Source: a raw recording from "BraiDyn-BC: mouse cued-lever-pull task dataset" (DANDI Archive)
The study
Water-restricted, head-fixed mice learned over 15 sessions to pull a lever with the right forelimb within 1 s of a tone and hold it for water, while activity across the dorsal cortex was imaged. The dataset links cortex-wide activity to movement and to behavioural change during learning.

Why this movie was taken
It is one excerpt of many recordings, not chosen for its content. Awake male VGluT1-Cre::Ai162 mouse, 126 days old; GCaMP6s in excitatory neurons reports population calcium, not single cells. Imaged through intact skull; olfactory bulbs top, visual cortex bottom, left hemisphere left. Left panel: blue-excited fluorescence, fixed contrast. Right panel: blue minus violet dF/F, reducing blood-flow signals (some remain on vessels), against each pixel's 25th percentile in the clip, -8.7% (black) to +29.9% (white). 199 frames, 0-59.4 s, about 0.3 s each (9 raw frames averaged), so faster events are blurred. No scale. Tones (0.2 s) with too short a pull: 3.9, 9.1, 13.3, 21.4, 25.9, 33.2, 38.7, 48.2 s; with no pull in time: 43.6, 52.5, 57.3 s. No water drops listed. Pulls also occur outside tones (e.g. 17.6, 29.2 s); licks are often near pulls. Load-sensor movement is highest in the 26-28 s bin.

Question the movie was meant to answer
Does cortical activity change around tones, pulls, licks or body movement, and if so where and when?

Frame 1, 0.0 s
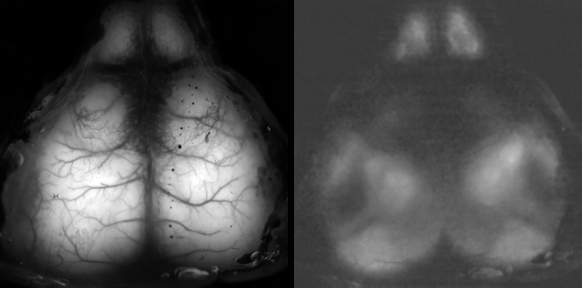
The glutamatergic neurons of the dorsal cortex and olfactory bulbs supply this signal: GCaMP6s fluoresces more when spiking and synaptic input raise calcium in VGluT1-expressing cells, so each pixel sums many somata, dendrites and axons. Surface vessels cross both hemispheres and absorb light, which is why the blood-flow-corrected map is the better guide to activity. In other mouse work, frontal motor areas help plan and drive forelimb and licking movements, somatosensory areas receive touch and limb feedback, and callosal and thalamic pathways coordinate the hemispheres. The experiment asks how these areas are engaged when a well-trained mouse hears a tone, pulls a lever with its right forelimb and licks.

Before the first tone, the cortex is already active, in a patterned, roughly bilateral state. Calcium is raised in central-parietal patches, probably limb and trunk somatosensory cortex, with the right one extending into a stronger anterolateral spot. Lateral bands, posterior regions in or near visual cortex and both olfactory bulbs are also raised, whereas medial frontal cortex sits near its low reference level. This could reflect spontaneous activity, arousal, sniffing or small body movements; one frame cannot separate these, and GCaMP6s's slow decay may carry over earlier activity.

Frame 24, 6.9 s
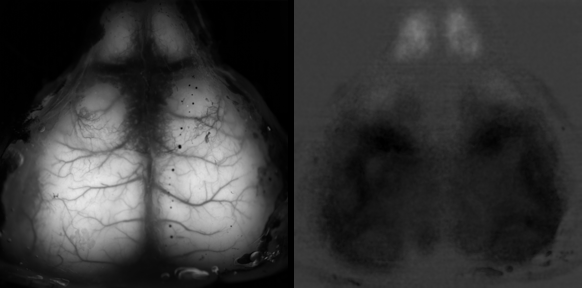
The excitatory networks of both hemispheres pass through a sequence of largely mirrored states and end in a widespread low. Central-parietal, probably limb and trunk somatosensory, populations first strengthen, peaking at 1.2-1.5 s and higher on the right (about 22% against 16%), while the load sensor records twice its session average (0-2 s). They fade by 2.4-2.7 s as frontal and lateral cortex drops below reference, although the blood-flow correction supplies most of that drop. Right posterior, probably visual, cortex instead climbs to its highest level of the clip at 2.7 s, about twice the left.

Frontal calcium has recovered by 3.3 s, before the 3.9 s tone, so the tone cannot have started this rise. At 4.2 s, with the first pull and lick contacts, the sagittal sinus flares far above neighbouring cortex, which is vascular rather than neural.

The parietal pattern returns on both sides by 4.5-4.8 s and lasts to about 6.0 s, alongside pulling (4.5-5.6 s) and licking (4.2-5.6 s), while frontal calcium fades and the olfactory bulbs rise. Movement feedback is the likeliest drive, without clear left dominance for the right forelimb. Once the bout ends, most of the cortex falls below reference by 6.9 s while the bulbs stay raised. Callosal coupling and a shared drop in thalamic or arousal drive could explain this synchrony.

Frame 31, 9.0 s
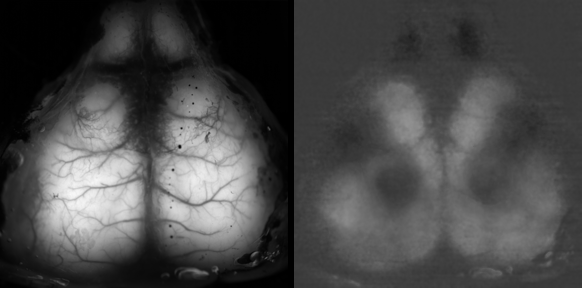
The cortex rebounds from the low into a nearly opposite state: midline and posterior networks become active while limb and trunk somatosensory cortex lags. The low first deepens laterally and anteriorly at 7.2 s, when left posterior, probably visual, cortex is already rising, so recovery is not fully mirrored. Medial frontal cortex follows at 7.5 s, and by 7.8 s both hemispheres have rebounded, with paired lateral foci, possibly auditory or posterior barrel cortex. At 8.1 s anterolateral secondary motor cortex fires a brief bilateral burst to about 15%, the strongest signal of the interval, which has halved by 8.4 s.

By 9.0 s, calcium is raised from secondary motor cortex back through probable retrosplenial to visual areas, around rounded parietal patches near reference. Anterolateral cortex dips at 8.7 s and partly recovers, while the olfactory bulbs fall below reference. In other mouse work, ongoing cortical fluctuations are largely bilateral and most so near the midline (PMC6510533), as here.

This state precedes the 9.1 s tone, and no pull or lick is recorded between 5.6 s and 9.3 s, so neither started it. Anticipation, unrecorded whisking, an arousal shift or spontaneous switching could have.

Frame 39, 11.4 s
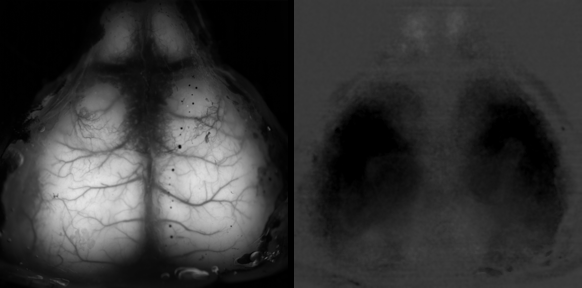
The excitatory networks pass from a cortex-wide activation around the tone and short pull through a sensory phase into a deep, bilateral low. By 9.3 s calcium has risen across both hemispheres, strongest in secondary motor cortex and partly filling in the parietal patches. Tone, pull, licking and arousal could all contribute, since pulling and licking both begin at 9.3 s; the medial frontal part was already active before the tone.

Frontal calcium then fades while oblique bands in probable limb and mouth somatosensory cortex stand out at 9.6-10.2 s, the right stronger, as pulling and licking continue to 9.9 s, so movement feedback is the likeliest drive. Posterior visual areas and the olfactory bulbs are strongest at 10.5 s, possibly reflecting arousal and sniffing.

By 11.4 s frontolateral and somatosensory cortex is up to 9% below reference, while midline cortex stays closer to it. The uncorrected fluorescence falls nearly as far, so this is mainly a fall in calcium and not a blood-volume effect. Reduced thalamocortical drive or recurrent inhibition after the burst may explain it. The low at 6.9-7.2 s likewise followed the end of a pull-and-lick bout.

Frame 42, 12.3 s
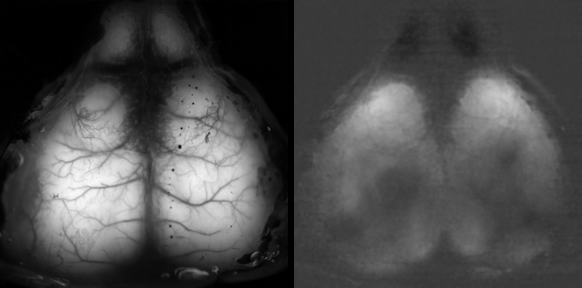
The excitatory networks escape the low from the front this time, unlike the earlier rebound, in which posterior cortex rose first. At 11.7 s paired foci appear in anterolateral frontal cortex, probably secondary motor cortex including the region linked to planning licks in other mouse work (PMC8285666), while lateral somatosensory cortex is still below reference. By 12.0 s calcium has risen along the lateral bands and in probable retrosplenial and visual cortex, and by 12.3 s the frontal populations are strongest, near 20% in both hemispheres. The parietal limb and trunk patches lag again, the left more clearly.

Recurrent frontal excitation with thalamic and callosal coupling could recruit both sides this quickly. The rise comes about 1 s before the 13.3 s tone, and no lick or pull is recorded since 9.9 s, so tone, licking and pulling did not trigger it; anticipation, preparation or spontaneous rebound could have. The olfactory bulbs fall below reference as cortex rises, as around 9.0 s. Their violet-excited signal barely changes, so this is unlikely to be blood volume and may reflect changed sniffing.

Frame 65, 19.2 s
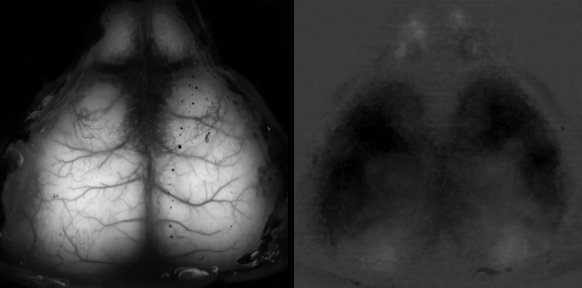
The excitatory networks run through the frontal-to-sensory sequence twice, once around a tone and once around an untimed pull, so the tone is not required for it. The frontal rise already under way before the 13.3 s tone becomes cortex-wide by 13.5 s, and tone, the immediate pull or licking could each add to it. By 14.7 s frontal calcium is back near reference, while oblique bands in probable limb and mouth somatosensory cortex, visual cortex and the olfactory bulbs are high, probably as movement feedback and sniffing-related input arrive.

Frontal cortex is active again at 15.6 s while parietal and posterior areas are below reference. At 16.8 s it is joined by lateral foci, possibly barrel cortex. No lick is recorded between 14.0 and 17.7 s, so this fits preparation or anticipation better than licking. Visual cortex then climbs from 17.1 s and is already near 17% at 17.4 s, before the 17.6 s pull, perhaps with arousal. By 18.0 s activity is broad and strongest posteriorly, with right anterolateral and lateral cortex exceeding left, not the contralateral bias a right-forelimb pull would predict.

By 19.2 s frontolateral cortex is deeply low, while posterior cortex stays nearer reference, resembling the 11.4 s low.

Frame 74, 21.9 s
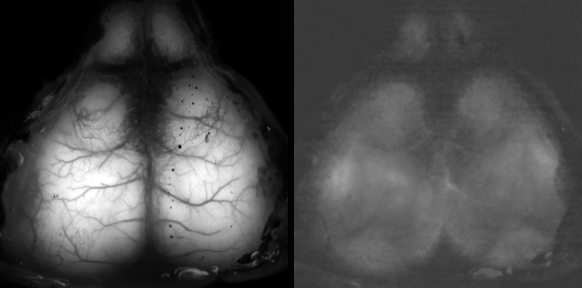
The excitatory networks leave the low through a fast frontal-lateral burst, then build a slower, broader state around the tone. By 19.8 s secondary motor cortex and paired lateral foci, possibly barrel, mouth or auditory cortex, are strongly active while parietal limb and trunk patches stay low. No tone, lick or pull is recorded near this burst, so whisking or a spontaneous sensorimotor event fits better. It fades by 20.4 s, with lateral somatosensory cortex below reference and the bulbs again falling after the frontal rise.

Frontal, left lateral and right posterior populations are active again by 21.0 s, before the 21.4 s tone. In the frame containing the tone both frontal areas and both lateral foci jump, the right lateral most (by about 9%), while parietal and retrosplenial cortex dips. A tone response is possible, but the near-identical 19.8 s burst had no tone. The foci are weaker by 21.6 s. The parietal patches fill in only by 21.9 s, with a clearer band on the left, perhaps right-forelimb feedback as the mouse licks (21.7-22.0 s) and pulls (22.0 s), while frontal calcium eases and the bulbs recover. Bright branching lines at the midline are probably residual vessel signal.

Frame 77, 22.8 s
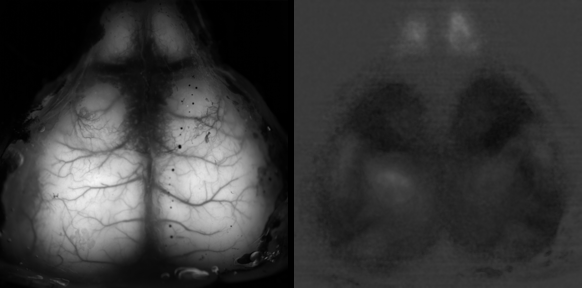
The excitatory networks again move from a frontal to a sensory phase and into a low, but this time one left-hemisphere population outlasts the rest. By 22.2 s frontal calcium is fading while left parietal, lateral somatosensory and posterior visual populations and both olfactory bulbs strengthen. Frontal cortex falls to or just below reference by 22.5 s and deeply below it by 22.8 s, and lateral and posterior areas follow.

The compact left parietal focus stays slightly above reference at 22.8 s, while its right counterpart has nearly disappeared. This is the clearest left bias so far after a tone and short pull, and fits feedback from the right forelimb, adding to the hint at 21.9 s. The focus could also lie in hindlimb or trunk cortex and reflect posture, and slow GCaMP6s decay may prolong it. The bulbs remain active as cortex falls, so the drop is not shared by all imaged excitatory tissue; sniffing could sustain them.

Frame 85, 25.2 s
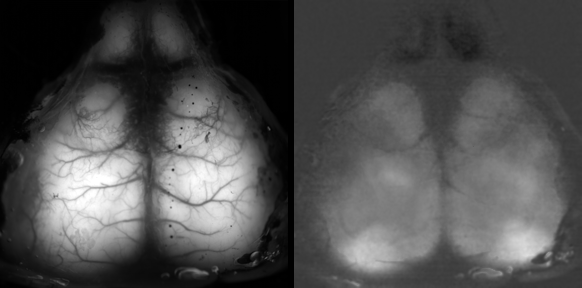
The excitatory networks fall into a deep lateral low, then rebuild activity from frontal and lateral sites to the whole dorsal cortex, all before the 25.9 s tone. At 23.4-23.7 s frontolateral and somatosensory populations are far below reference while the midline stays near it; uncorrected fluorescence falls almost as far, so calcium itself is low. By 24.0 s secondary motor cortex and paired lateral foci, the right stronger, have switched on together, as around 19.8 s. No lick is recorded between 22.0 and 25.8 s, so whisking or spontaneous rebound fits better than licking.

The lateral foci then weaken as midline, probably retrosplenial, cortex joins at 24.3 s. Left visual cortex leads its right counterpart, as at 7.2 s, but both are strong by 24.9 s and dominate at 25.2 s, when anterolateral somatosensory cortex has also filled in. Arousal or anticipation could drive this spread.

The left parietal focus re-emerges in the same place without a new tone or a recorded pull, weakening its reading as feedback specific to the tone-evoked pull. The bulbs again fall as cortex rises.

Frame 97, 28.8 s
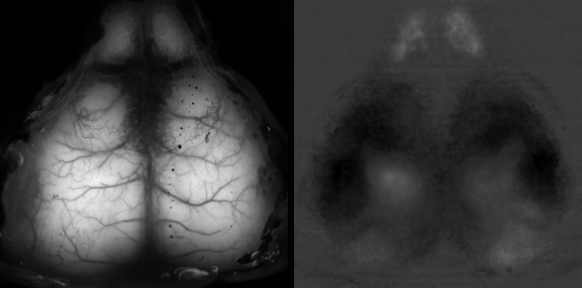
The excitatory networks enter their longest limb and trunk somatosensory phase so far, as the load sensor records its greatest movement (26-28 s bin). By 25.5 s, before the 25.9 s tone and just before lick contacts begin at 25.8 s, calcium is already surging in right lateral cortex, probably barrel and neighbouring somatosensory areas, in both parietal patches and in visual cortex. The tone therefore did not start this phase. The left side shows a narrower limb band; whisking or movement to one side could explain this asymmetry.

By 26.4 s parietal populations on both sides are strongly active, and they stay so through 27.6 s, with pulls at 26.6 and 27.4 s, as frontal cortex drops below reference and the lateral, probable barrel, region dims. Uncorrected fluorescence rises about 15% at 27.0 s; the blood-flow correction adds the rest, so the phase is real but its size is less certain. Sustained proprioceptive and touch feedback is the likeliest drive. The bulbs reach their clip maximum near 27.3 s, perhaps through sniffing.

The left patch outlasts the right from 27.3 s (29% against 20% at 27.6 s), its peak moving toward the midline, and is the brightest cortical site left in the 28.8 s low. This favours hindlimb or trunk feedback over a signal specific to the forelimb pull, though slow GCaMP6s decay may prolong it.

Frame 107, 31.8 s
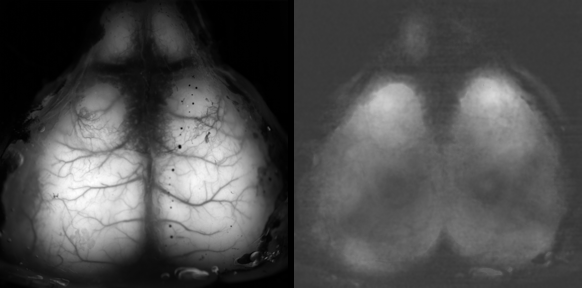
The excitatory networks pass briefly through a left-weighted sensory phase around the untimed 29.2 s pull, then settle into the most sustained frontal activation so far. Frontal cortex and small lateral foci jump from the low at 29.1 s, in the frame that contains the pull. At 29.4 s calcium is moderately raised across frontal, parietal and lateral cortex. By 29.7 s frontal cortex is back near reference while the left parietal population stands out (about 11% against 4%), now extending anterolaterally toward probable forelimb cortex. No lick accompanies this pull, so the extension fits right-forelimb feedback without mouth movement, but the focus was already left-biased before the pull, so hindlimb or posture signals may contribute.

By 30.3 s anterior secondary motor populations are strongly active on both sides, and they reach about 26% at 31.5 s as parietal activity fades. No lick or pull is recorded and body movement is low (30-32 s), so recurrent frontal-thalamic excitation during preparation or anticipation fits better than licking. Posterior, probably visual, cortex falls below reference at 30.9-31.5 s, more deeply on the right, so this is not a global arousal rise. By 31.8 s retrosplenial and visual areas have joined, with the parietal patches lagging, over 1 s before the 33.2 s tone. The bulbs again fall as frontal cortex rises.

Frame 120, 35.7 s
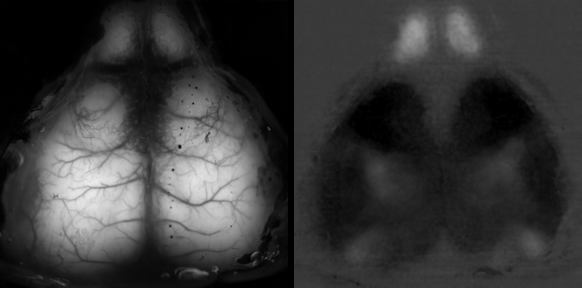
The excitatory networks complete another frontal-to-sensory-to-low sequence around the 33.2 s tone and short pull, and its sensory phase engages both sides, the right more strongly. Secondary motor calcium eases at 32.4 s, then strengthens again by 33.0 s together with lateral, probably barrel or mouth, and visual cortex. Anticipation, preparation or whisking could drive this, since licks are not recorded until 33.5 s, though frame averaging may just include the tone.

By 33.6 s frontal activity is fading while lateral and visual populations stay strong; the bright sagittal sinus is probably residual vessel signal. At 33.9-35.1 s oblique limb-to-mouth somatosensory bands stand out on both sides as the mouse licks (33.5-34.4 s) and pulls (33.8-34.6 s). The anterolateral part of the right band is clearly stronger (about 17% against 9% at 34.5 s), fitting feedback from whole-body or orofacial movement better than from the right forelimb alone.

By 35.7 s frontal cortex is deepest in the low, while faint parietal and posterolateral foci linger. The bulbs recover while frontal cortex is still active and stay high afterwards, so their opposition is not strict; sniffing may drive them separately.

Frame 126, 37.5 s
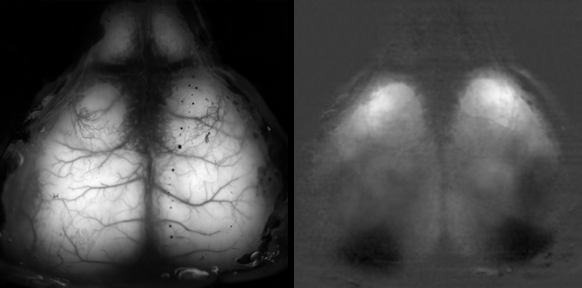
The excitatory networks recover from the low in a front-to-back order and build strong bilateral frontal activity while probable visual cortex is left behind. The deepest part of the low shifts from frontal cortex to lateral somatosensory cortex at 36.0 s and to central and posterior cortex at 36.3 s, when anterolateral frontal foci appear, the right slightly stronger. By 36.6 s medial secondary motor cortex and paired lateral, probably barrel, foci have joined. The lateral foci fade by 36.9 s, whereas frontal calcium keeps climbing to about 25% at 37.5 s. No lick or pull is recorded in this interval after 34.6 s, so recurrent frontal-thalamic excitation during preparation or anticipation fits better than licking.

Posterolateral, probably visual, populations sink below reference on both sides by 37.2 s even as retrosplenial midline cortex rises at 37.5 s, so these areas can separate. A similar posterior dip accompanied the sustained frontal state at 30.9 s; competing network states or changed visual input could explain it, although the blood-flow correction supplies about half of this dip.

The right parietal patch now leads the left, so the left bias is not fixed. The frontal rise begins over 2 s before the 38.7 s tone, and the bulbs fall as it starts.

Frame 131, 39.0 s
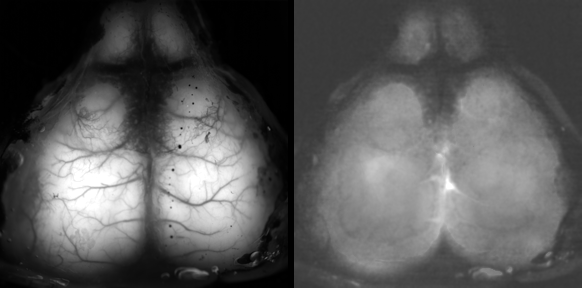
The excitatory networks shift from a mainly frontal state to nearly uniform activation around the 38.7 s tone and short pull. Secondary motor calcium eases at 37.8 s while posterolateral foci, possibly auditory or posterior barrel cortex, switch on, the left first brighter and the right more prominent at 38.1 s. Frontal cortex strengthens again by 38.4 s, when a left focus stands out just anterolateral to a still-quiet parietal patch, probably in forelimb cortex. It precedes the tone, so preparation or an early limb movement fits better than tone-evoked feedback.

By 39.0 s, as licking (39.0 s) and the pull (39.1 s) begin, frontal calcium has dropped by nearly half, the left focus has broadened, the parietal patches have filled in, visual cortex has lost its low and the bulbs have risen, as movement feedback, arousal and sniffing might produce. The sagittal sinus and its branches brighten abruptly, as in several earlier tone-pull events. The sinus brightens under both excitation lights, whereas sideways image shift stays about a tenth of a pixel, so venous emptying or a pressure change is likelier than sideways motion. The cortical rise appears at nearly the same size in uncorrected fluorescence, so the sinus does not create it.

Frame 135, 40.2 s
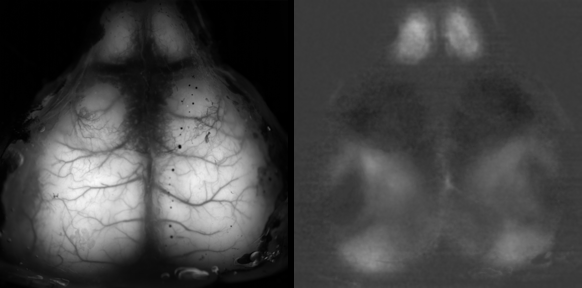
The excitatory networks turn the near-uniform post-pull activation into a distinct sensory phase, then begin to slide into a low from the front. By 39.3 s limb and trunk somatosensory populations have strengthened on both sides while frontal calcium fades, so the reorganization is regional and not just a shared drop in signal. At 39.6–39.9 s these populations form oblique bands around a quieter lateral field, probably barrel cortex, which dips sooner and more clearly on the left. The left band keeps a sharper anterolateral focus, fitting right-forelimb feedback, but the strong right band points to wider body or orofacial input.

Posterolateral visual populations, below reference at 37.2 s, become strong by 39.9 s and outlast the parietal bands, while the bulbs stay high; arousal and sniffing could contribute. By 40.2 s frontolateral cortex is below reference. The sagittal sinus signal fades over about 1 s, so brief motion alone is a less complete explanation and venous change may contribute.

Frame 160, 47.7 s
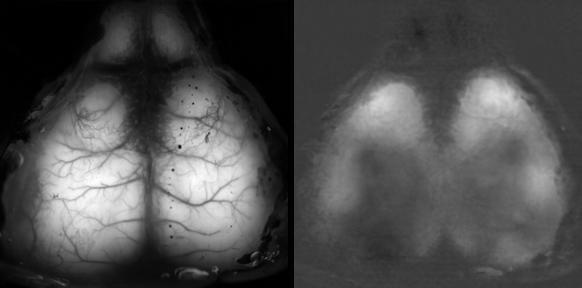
The excitatory networks run another frontal-to-sensory-to-low sequence around the 43.6 s tone, although the mouse makes no pull at all between 39.7 and 48.4 s, so a pull is not required for it. From a deep low at 41.7 s, frontal cortex jumps to about 10% by 42.0 s while posterior cortex is still low. By 42.6 s small paired parietal foci and a right visual patch have appeared, and at 43.2 s frontal and lateral foci strengthen over low visual cortex, all before the tone.

In the frame containing the tone, visual cortex swings from below reference to about 10%, and by 43.8 s activity is broad and strongest in visual and probable retrosplenial cortex. The tone or a linked arousal or body response could drive this. The sagittal sinus brightens at 43.8-44.1 s, so that signal is not tied to pulls either.

The mouse licks at 44.0-44.7 s, and oblique limb-to-mouth bands develop from 44.4 s and stand out on both sides at 45.3 s as frontal calcium fades and the bulbs rise. Without a pull, orofacial or body movement is their likeliest source. At 46.5 s anterolateral frontal cortex is strongly active over a deep posterior low. Lateral, probably barrel, foci burst to nearly 20% on both sides at 46.8 s, fade, and rejoin by 47.7 s, more strongly on the right, before the 48.2 s tone. The bulbs have fallen to or below reference.

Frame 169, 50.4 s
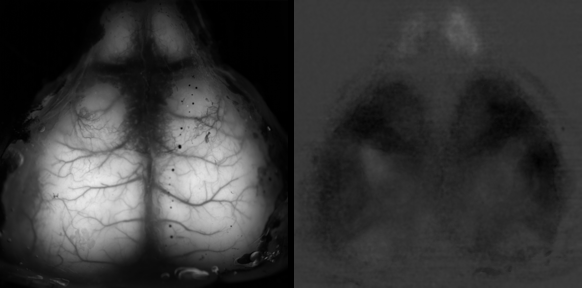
The excitatory networks run the frontal-to-sensory-to-low sequence again around the 48.2 s tone and short pull, now with an intense lateral burst. By 48.0 s the lateral foci, probably barrel cortex, surge on both sides while frontal cortex stays strongly active. Both sites were already active at 47.7 s, so whisking or preparation fits better than a tone response, although the 48.0 s average may just reach tone onset.

By 48.6 s frontal calcium is easing, the left lateral focus outlasts the right, and the parietal patches and bulbs have risen. By 49.2–49.8 s activity has moved to oblique limb-to-mouth bands and compact posterior, probably visual, areas, as movement feedback and arousal might produce.

By 50.4 s frontolateral cortex is deeply low, yet the left anterolateral parietal focus remains faintly visible and its right counterpart barely so. Right-forelimb feedback could explain this, but posture or slow GCaMP6s decay remains possible. The right bulb stays more active than the left.

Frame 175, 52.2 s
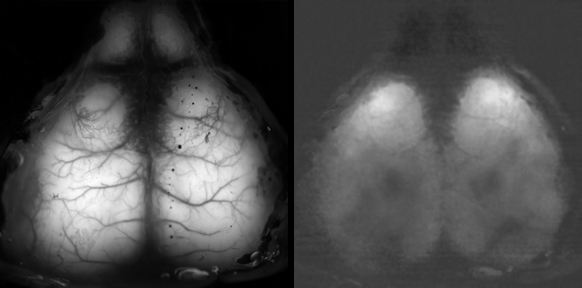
The excitatory networks hit a cortex-wide low, then recover through a brief lateral burst into strong frontal activation, all before the 52.5 s tone. At 50.7 s the left parietal focus has almost faded into the low. Uncorrected fluorescence is just as low over most cortex, so calcium has really fallen. By 51.0 s secondary motor cortex has switched on in both hemispheres, with faint lateral foci and low parietal and visual areas. The lateral, probably barrel, populations surge at 51.3 s, about twice as strongly on the left, but fade sharply by 51.6 s, the right more completely. Such a short burst fits a whisking bout or a spontaneous sensorimotor event.

Frontal calcium instead keeps climbing, strongest anterolaterally and near 24% by 52.2 s, as retrosplenial, lateral and visual cortex fill in. No lick or pull is recorded after 49.1 s and body movement is low (0.3 of the session average at 50-52 s), so recurrent frontal-thalamic excitation during preparation or anticipation fits better than licking.

The parietal limb and trunk patches lag again and lie posteromedial to the faded left focus, suggesting neighbouring but distinct body representations. The bulbs fall as frontal cortex rises, the left first.

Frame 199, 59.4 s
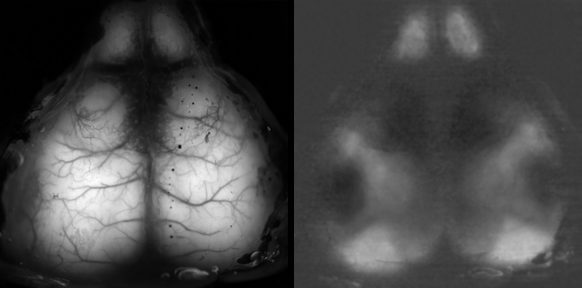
The excitatory networks give two different outcomes around two tones with no pull, and licking separates them. In the frame containing the 52.5 s tone, lateral, possibly barrel or auditory, foci jump by about 9% on both sides as frontal calcium eases; the tone could evoke this, although similar bursts occurred without tones. No lick follows. At 53.4 s frontal calcium is reduced but still raised, and only a modest, right-weighted anterolateral somatosensory response appears, with little change in the bulbs.

Frontal cortex then climbs to its highest level of the clip, near 29% at 54.9 s, with anterolateral somatosensory cortex near 27% at 55.2 s over low visual cortex, and activity is cortex-wide by 55.8 s. No lick or pull is recorded from 49.1 to 57.6 s and body movement is low, so licking and gross movement are poor explanations; preparation, anticipation, whisking or spontaneous activity remain.

At 57.0 s frontal, lateral and visual cortex are active while probable retrosplenial cortex is near reference, so frontal and retrosplenial areas do not always rise together. After the 57.3 s tone the mouse licks (57.6-58.3 s): frontal calcium falls from about 23% to 3% by 58.5 s, the bulbs rise to about 12%, and limb-to-mouth bands and visual cortex stay high, so they dominate. By 59.4 s frontal and probable barrel cortex are near or just below reference.

A pull is therefore unnecessary for the sensory phase, and a tone does not guarantee it. Licking and body movement probably shape it.

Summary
Excitatory neurons of the dorsal cortex work as long-range networks, probably coupled through callosal and thalamic loops, and GCaMP6s reports their summed calcium. Over 59.4 s they moved repeatedly through a loose, largely bilateral sequence. Frontal, probably secondary motor, populations rose first, often with lateral, possibly barrel or auditory, foci (12.3, 19.8, 46.8, 51.3 s). Activity then became broad, often near tones (9.3, 13.5, 39.0 s). As licking or pulling began and frontal calcium fell, limb-to-mouth somatosensory bands, visual cortex and often the olfactory bulbs dominated (14.7, 39.9, 58.2 s). A frontolateral or cortex-wide low often followed (11.4, 19.2, 50.7 s).

The sequence varied: posterior cortex led the rebound at 7.2 s, and the largest frontal activation (54.9 s) came without recorded licks or pulls. The longest parietal phase, 26.4-27.6 s, coincided with the greatest load-sensor movement and left a left parietal focus at 28.8 s. Slow indicator decay prolongs these states. Most deep lows also appear in uncorrected fluorescence, so they are largely real falls in calcium; the blood-flow correction matters more for the size of the peaks, where it adds about 2-7%.

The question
Yes, activity changes around these events, though one minute cannot prove causes. Before tones (1.5 to 0.3 s), anterolateral frontal calcium averaged 12% against 7% expected for randomly shifted tones, while the bulbs were low, so the tones did not start these rises. None of the 20 strongest frontal frames fell within a recorded lick, which fits preparation or anticipation better than movement itself. From 0.6 to 1.5 s after tones, parietal and visual signals were about double their shifted level while frontal calcium fell.

Licks and pulls can partly be separated. Tones with licks but no pull (43.6, 57.3 s) gave the sensory phase and bulb rise, whereas the 52.5 s tone, with neither, gave only a brief lateral jump and a modest somatosensory response. A pull without licks (29.2 s) gave a small, left-weighted parietal response. Body movement is the best-supported correlate: across 2 s bins it followed parietal calcium (r = 0.81; 0.72 without the largest bin) and the bulbs (0.68), but not frontal cortex (-0.25). The parietal link recurred in this mouse's day-10 session (0.86) and in two other mice. In its day-4 session, with no pulls or licks, tones were followed by average rises of only about 1-4%, barely above chance. In other mice, widespread bilateral cortical activity likewise appears on trials with movement and is absent without it (PMC8324299). Left bias matching the right forelimb was inconsistent (22.8, 29.7 s against 18.0, 34.5 s). Averaging over 0.3 s blurs onsets, and with no water drops reward responses cannot be tested.

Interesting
1. The olfactory bulbs opposed frontal cortex (r = -0.57) and rose with licking and body movement. Their estimated violet signal barely changed, so blood volume is an unlikely cause; sniffing could link them. I am fairly sure of the pattern, which recurs more weakly in other sessions, though 33.6 s shows it is not strict, and unsure of the cause. Recording respiration would test it.

2. A compact left parietal focus outlasted its surroundings at 22.8 and 28.8 s in the same place, and a focus farther anterolateral stood out at 40.2 and 50.4 s. These may be hindlimb or trunk and forelimb representations reporting posture and pull. Confidence is moderate for the foci, low for their identity. Mapping with limb stimulation and tracking each limb on video would help.

3. Frontal cortex was most active in quiet, lick-free intervals (31.5, 37.5, 54.9 s), when probable visual cortex was low. The mouse may be withholding or preparing a pull, although other frontal states included visual cortex (31.8 s) and the correction supplies about half of the 37.5 s visual dip. Confidence is moderate for the frontal pattern, low for the visual one. Video of whiskers and pupil, then brief frontal silencing before tones, would test this.

